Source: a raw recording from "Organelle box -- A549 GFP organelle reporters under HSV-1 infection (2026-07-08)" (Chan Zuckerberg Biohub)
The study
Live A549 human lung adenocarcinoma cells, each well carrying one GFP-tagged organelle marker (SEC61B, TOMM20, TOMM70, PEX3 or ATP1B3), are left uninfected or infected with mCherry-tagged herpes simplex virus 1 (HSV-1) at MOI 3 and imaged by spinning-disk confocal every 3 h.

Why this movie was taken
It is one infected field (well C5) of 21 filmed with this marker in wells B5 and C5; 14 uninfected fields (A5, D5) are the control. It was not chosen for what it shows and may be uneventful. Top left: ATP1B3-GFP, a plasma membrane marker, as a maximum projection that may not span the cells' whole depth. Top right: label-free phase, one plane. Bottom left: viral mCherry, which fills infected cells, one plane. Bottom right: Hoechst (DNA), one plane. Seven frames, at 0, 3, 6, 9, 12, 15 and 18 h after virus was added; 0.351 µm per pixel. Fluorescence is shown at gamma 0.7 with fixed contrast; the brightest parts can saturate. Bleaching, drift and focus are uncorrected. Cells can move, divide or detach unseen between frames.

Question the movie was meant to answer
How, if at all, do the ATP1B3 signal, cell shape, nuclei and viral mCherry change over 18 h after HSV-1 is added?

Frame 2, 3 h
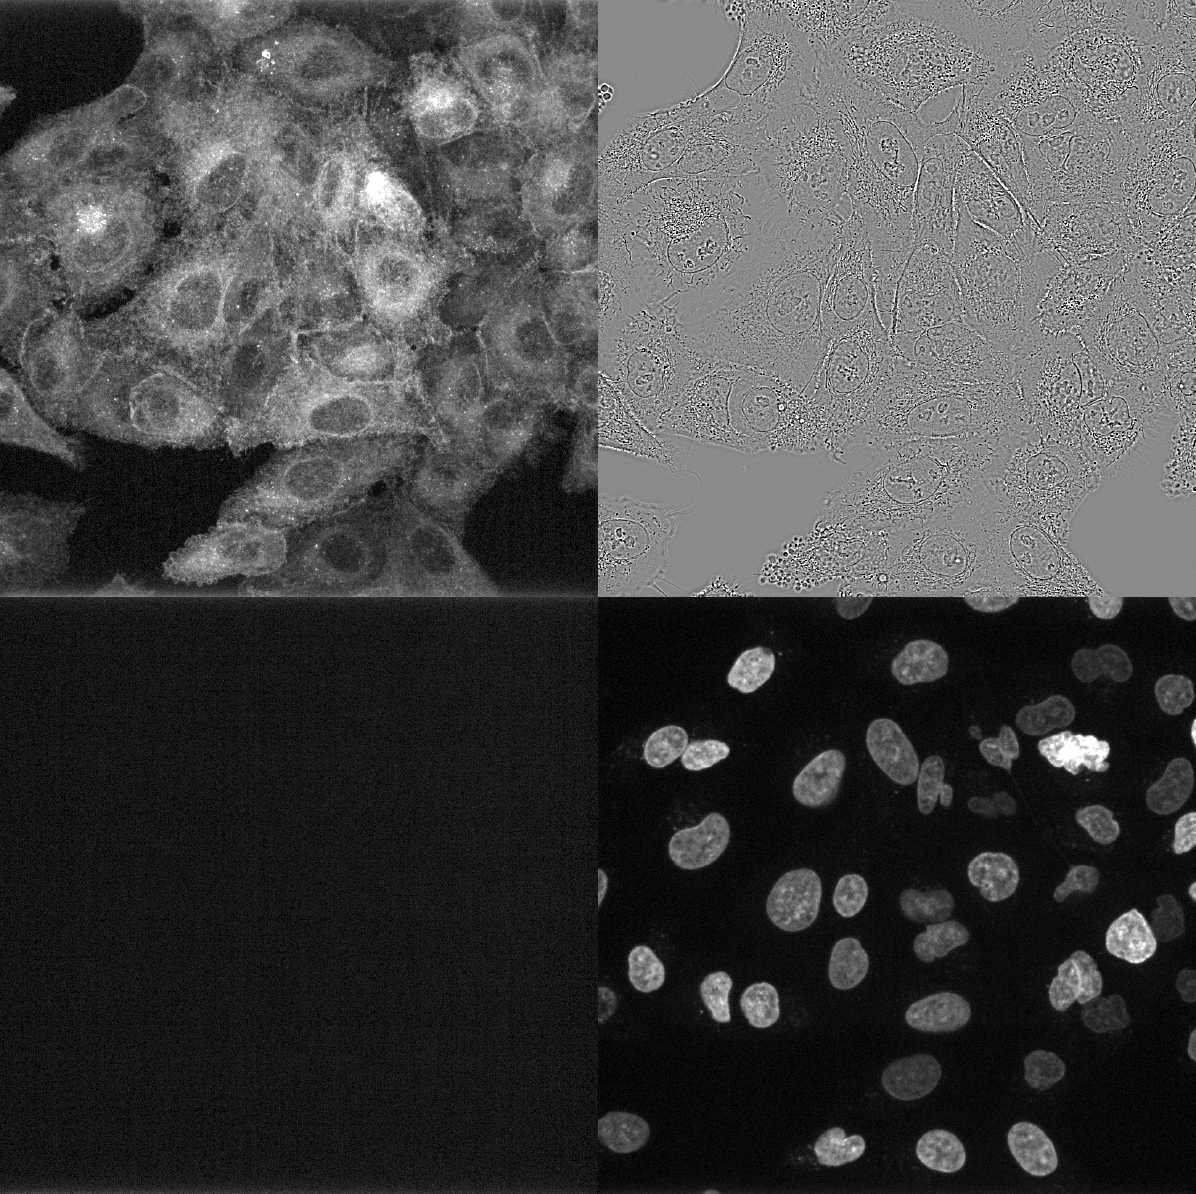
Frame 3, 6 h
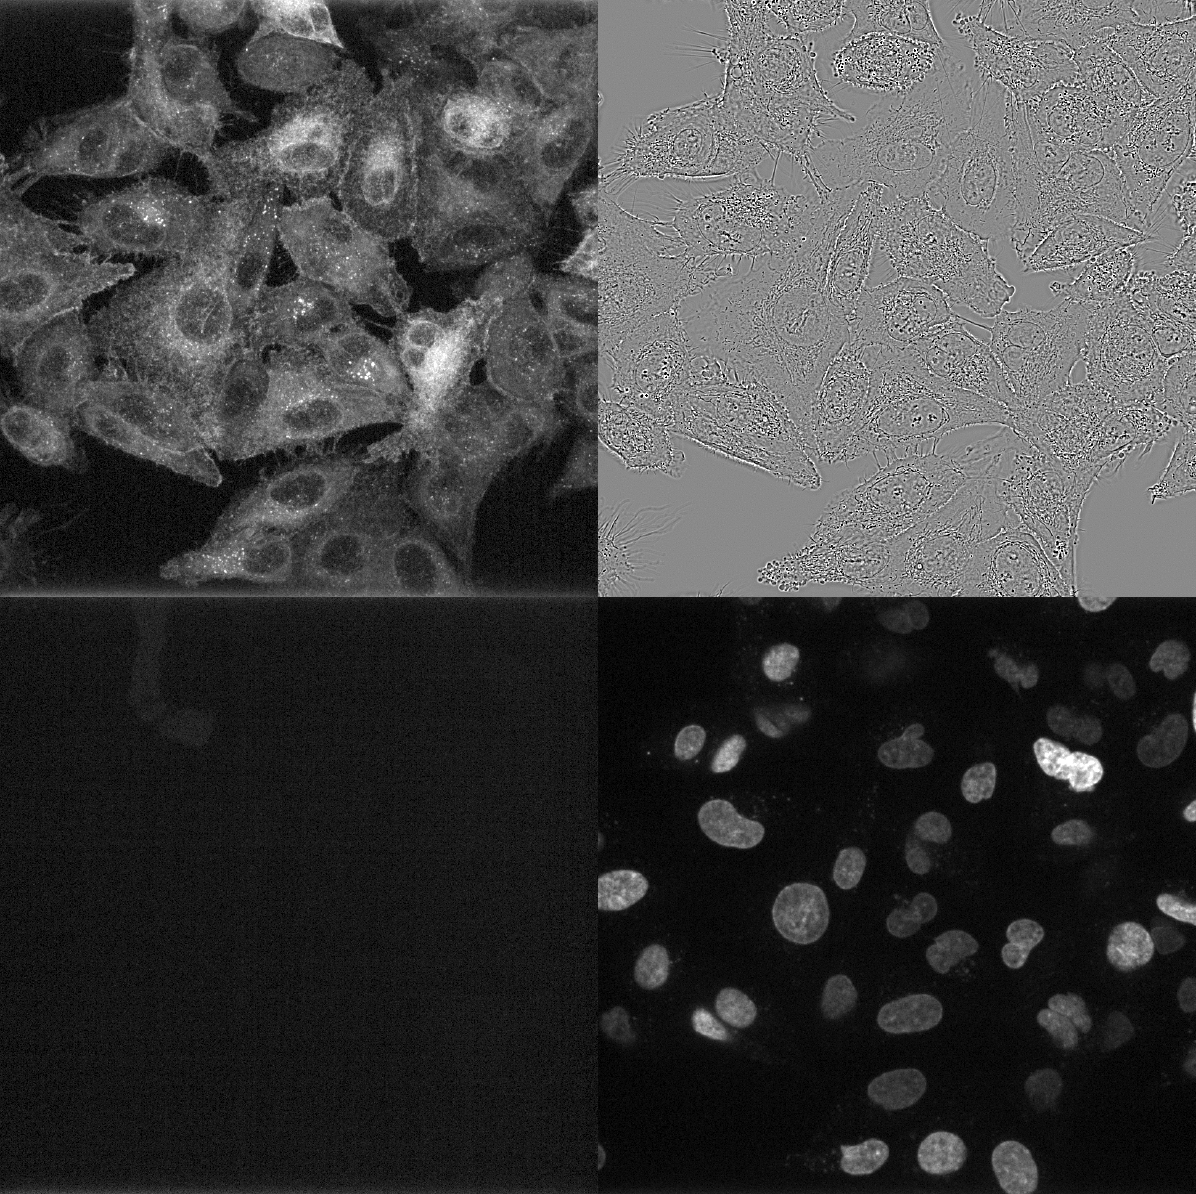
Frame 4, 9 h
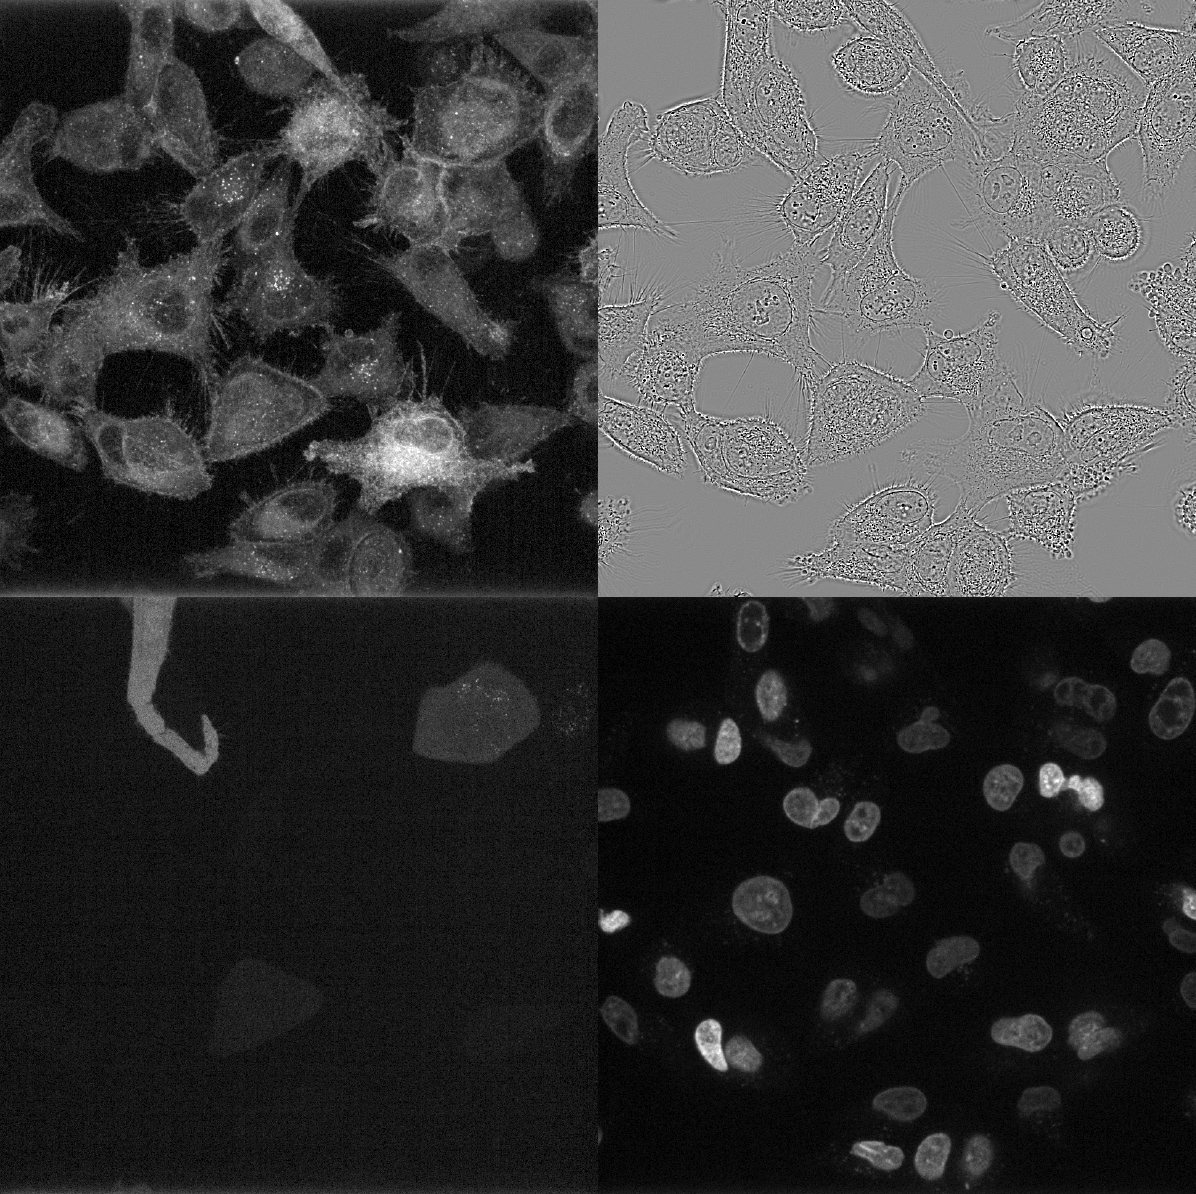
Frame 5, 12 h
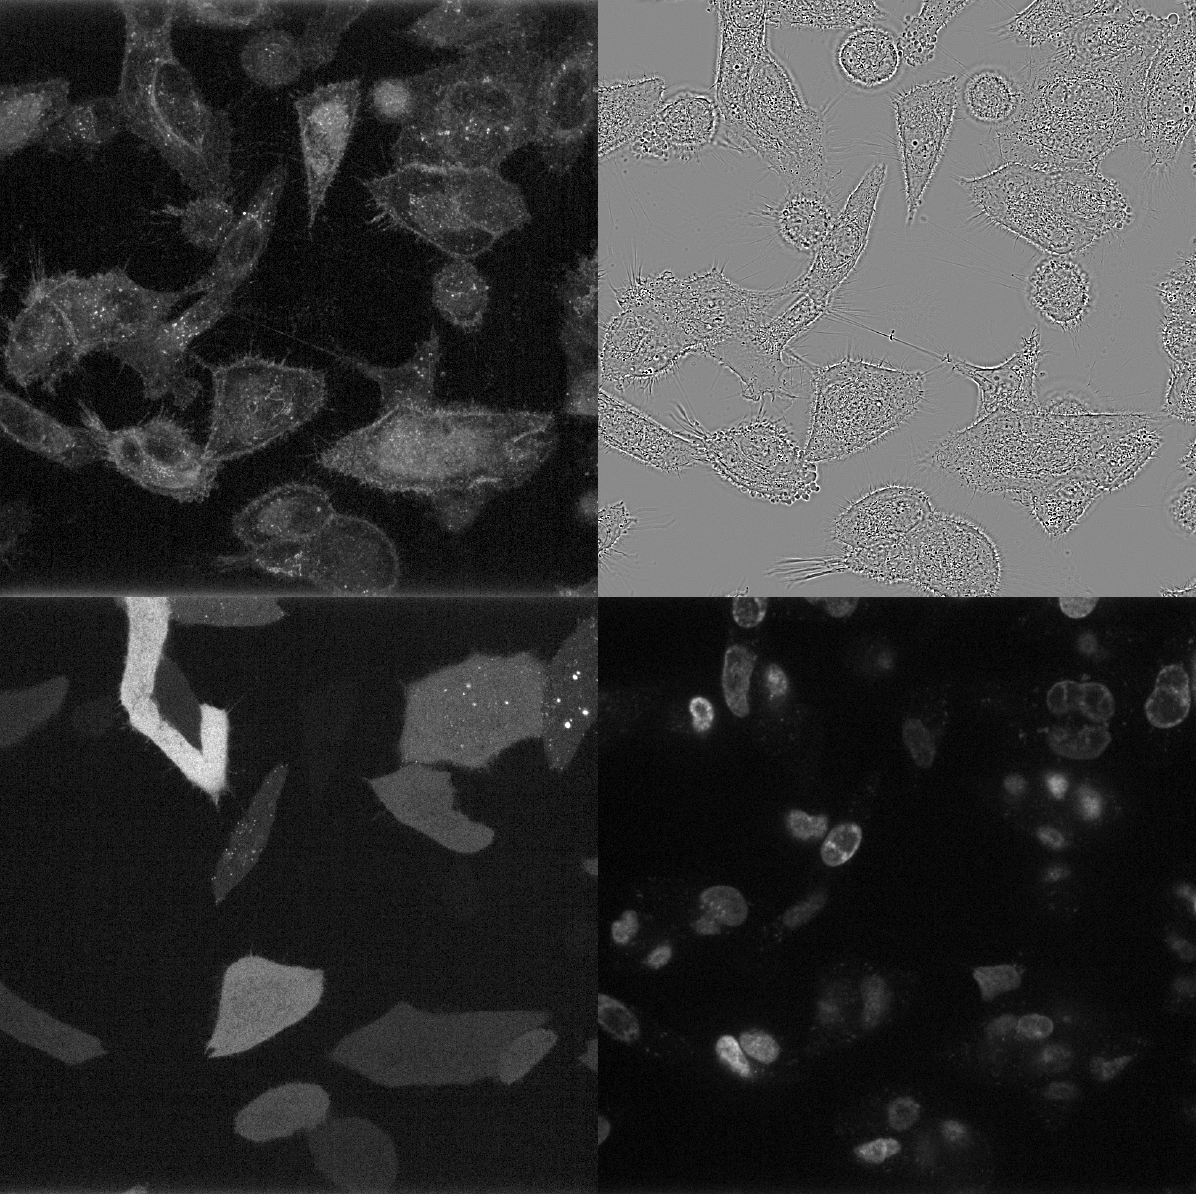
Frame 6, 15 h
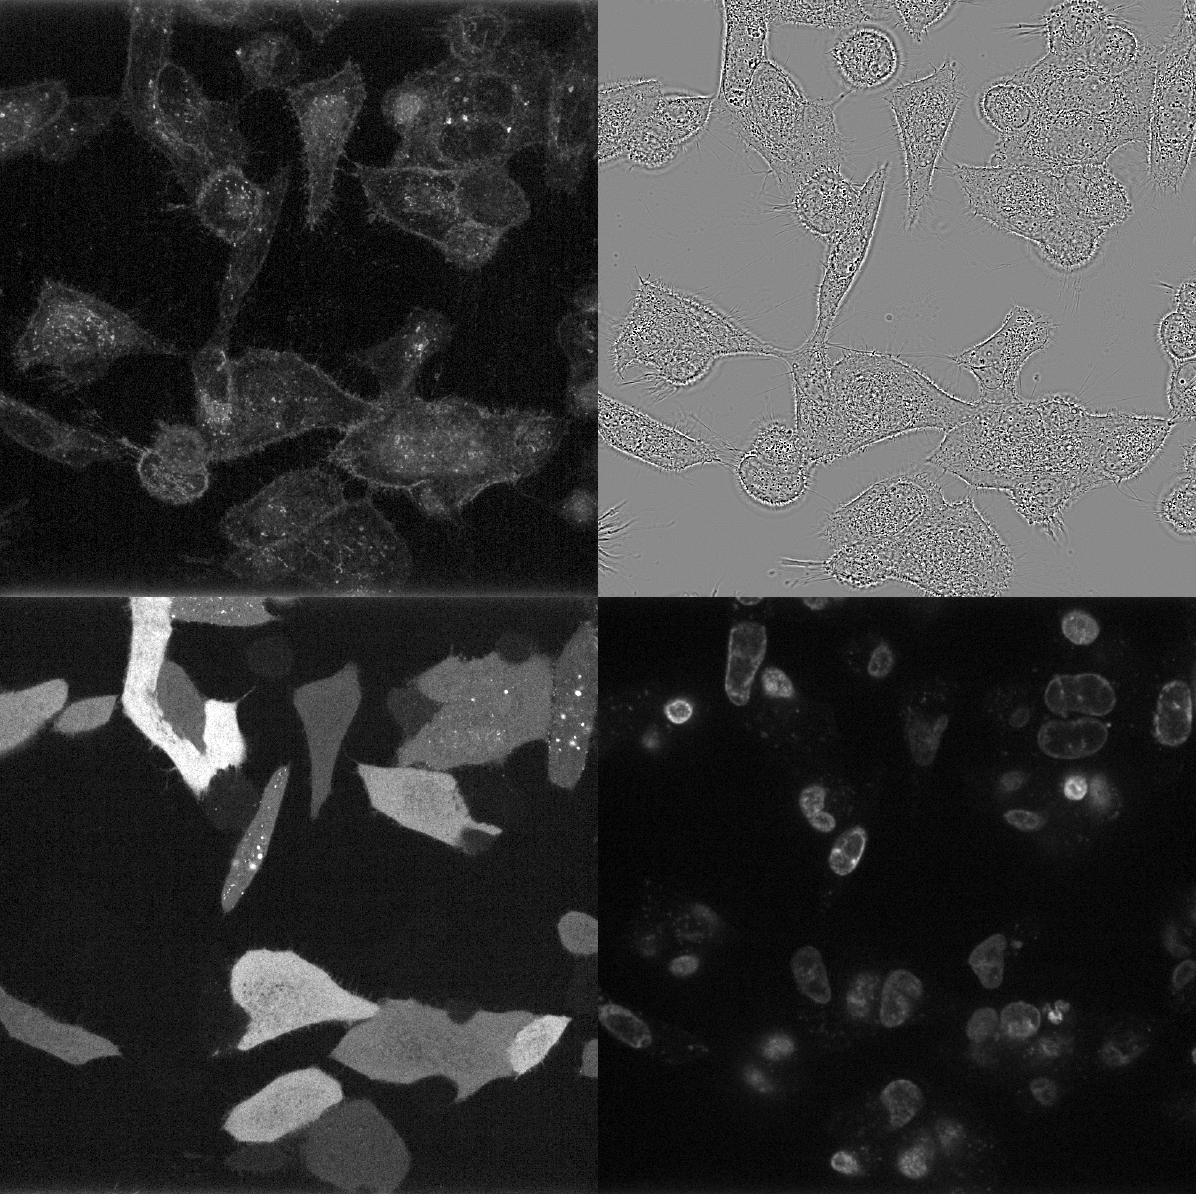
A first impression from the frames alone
The sheet retracts before most cells make visible viral reporter. Cells pull apart at 6-9 h and hang on ATP1B3-rich retraction fibres while only one to three cells show clear mCherry. Cover falls from about 83% to about 68% by 9 h, while uninfected sheets spread into their gaps. At MOI 3, most cells should have received virus, so immediate-early products or virion proteins acting below reporter detection are the simplest cause. Soluble signals or inoculum components acting on all cells would give the same order. The surviving fibres show that the cells contract or lose part of their adhesion, and do not simply detach.

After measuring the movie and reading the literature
Cells shrink apart before viral reporter shows
After herpes simplex virus was added, lung cancer cells pulled apart between 6 and 9 hours while most still showed no detectable viral red reporter; why the reporter-dark cells shrink was not tested.

Not tested, and not testable here: what makes the cells retract. There is no virus-free inoculum, inactivated virus or viral protein stain.

What is seen is firm at the level of the sheet. Uninfected A549 cells spread into their gaps, cover rising from 83-91% at 3 h to 94-99% at 9 h. In the main infected field the sheet holds to 3 h, begins to open at 6 h and is pulled apart by 9 h, cover falling from 87 to 66% with fine ATP1B3-positive fibres across the gaps. All four infected fields opened do this and neither control does, but they come from only two wells each.

Most cells are reporter-dark at that time: 81 of 140 in the four infected fields, 25 of 40 in the main one, by a cut that uninfected cells hardly cross (3 of 77). The reader's 'one to three clear cells' holds for normal display; averaging finds 15 of 40. By 18 h every segmented main-field cell is red.

The dark cells themselves tend to shrink: 15 of 22 tracked, against 4 of 24 uninfected (p=0.0015). This is weaker than the sheet result. In the main field it is 4 of 8, the control wells differ, and outlines are often wrong.

The cell-by-cell cause is less clear. For it, 9 of 11 cells that became red by 9 h had shrunk by 6 h, against 10 of 21 that stayed dark, but p runs from 0.045 to 0.22 with threshold. Against it, lit and dark cells had shrunk equally by 9 h (p=0.94), and shrinkage did not clearly predict lighting at 12 h. Distance from a lit cell made no difference (p=0.92), which gives no support to pulling by neighbours and leaves a shared signal open. I hold ordinary cytopathic effect ahead of a slow or insensitive reporter at about 60%, a soluble or inoculum effect at 25%.

Could processing make it? GFP dimming exaggerates cover loss, and the maximum projection may miss thin or out-of-range edges. Phase, which is neither GFP nor projected, shows a smaller fall. One mCherry plane, gamma 0.7 and 8-bit grey levels can hide faint reporter; 'dark' means below about 3 units, not uninfected. Three-hour gaps hide the true order within a step.

Nearest opened paper, PMC6249643, already reports HSV-1 cytopathic effect from 8-10 h in live HeLa cells; PMC5671993 reports staggered mCherry onset. What is left is a new case in A549, with the practical warning that mCherry-dark cells here should not serve as uninfected controls.

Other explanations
1. Soluble signal or inoculum component acting on all cells, about 25%. For: lit and dark cells shrink equally, and shrinkage of dark cells is unrelated to distance from a lit cell (Spearman -0.02, p=0.92, n=22; near 8/11 and far 7/11 shrank). The controls are described only as uninfected; no virus-free inoculum control is documented. Against: cover holds or rises from 0 to 3 h in all infected fields, so an immediate inoculum effect is unlikely; cells differ, with 7 of 22 dark cells not shrinking below 0.8; lit-later cells tend to shrink first. Not excluded.

2. Pulling or lost contact from lit neighbours, about 10%. Tested by distance to a lit cell: no relation per cell (above). By area, C_5_5 and B_5_6 lost more cover near lit cells (0.86 to 0.52 and 0.88 to 0.51 within 15 µm; 0.98 to 0.88 and 0.74 to 0.68 beyond 35 µm), but main did the reverse (0.89 to 0.69 near, 0.83 to 0.51 far) and B_5_8 was about equal. Mixed.

3. A late or insensitive reporter (single plane, maturation time, 3-unit floor) is part of the best explanation: 'before the reporter' need not mean 'before viral gene expression'.

4. Artefact for the retraction itself, about 5%: infected-well GFP dims (105 to 68) and enlarges threshold losses. Phase and visible gaps say it is not the whole cause.

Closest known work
Nearest: PMC6249643 (opened at passages). Live label-free imaging of HeLa cells infected with HSV-1-GFP under a CMV promoter at MOI 10. Same: HSV-1 cytopathic effect seen from 8-10 h in live cells; cytopathic effect described as apparently cell-autonomous. Differs: HeLa, higher MOI; the passages read make no per-cell comparison of HSV-1 shape change with reporter onset.

PMC5671993 (opened at passages): mCherry HSV-1 in Vero cells at MOI 5. Same: onset staggered by more than 3 h between cells. Differs: most onsets at 100-300 min, earlier than here; the passages read do not cover shape.

PMC5215335 (opened at passages): pUL7-pUL51 sits at focal adhesions and slows rounding of infected cells. Same: adhesion and rounding are under viral influence. Differs: viral mutants, and no reporter-dark cells.

PMC3735503 (abstract only): ICP4 is carried in the virion tegument; relevant only to the idea of early action by incoming proteins.

Left as new: only that A549 sheets open while about 60% of cells are below reporter detection in this dataset.

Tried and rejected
Went against my reading or gave nothing: lit and dark cells shrank equally by 9 h (p=0.94; a check's static areas had hinted lit cells were smaller, 518 versus 765 µm², p=0.06). Static area of 9 h-dark cells versus uninfected cells: 765 versus 825 µm², p=0.40. 3-9 h shrinkage did not predict lighting at 12 h, and one 6-9 h correlation ran the other way (later-lit cells shrank less, rho 0.46, p=0.047, dark n=19). Cells dark at both 6 and 9 h did not differ from controls at 6 h (p=0.34). Lit-later versus stay-dark is threshold-dependent (p=0.019; 0.05-0.18; 0.045-0.22). B_5_6, analysed after the first three, agrees in direction but is too small (3 versus 4 cells, p=0.23).

Rejected: GFP dimming as sole cause of cover loss. Not relied on: Hoechst brightness (controls dim too; dark versus control p=0.26) and smaller nuclei of dark cells (147 versus 187 µm², p=0.007), since single-plane Hoechst dims and shifts in focus. A check area ratios did not exclude cells cut by the edge at 9 h; a check does and replaces them.

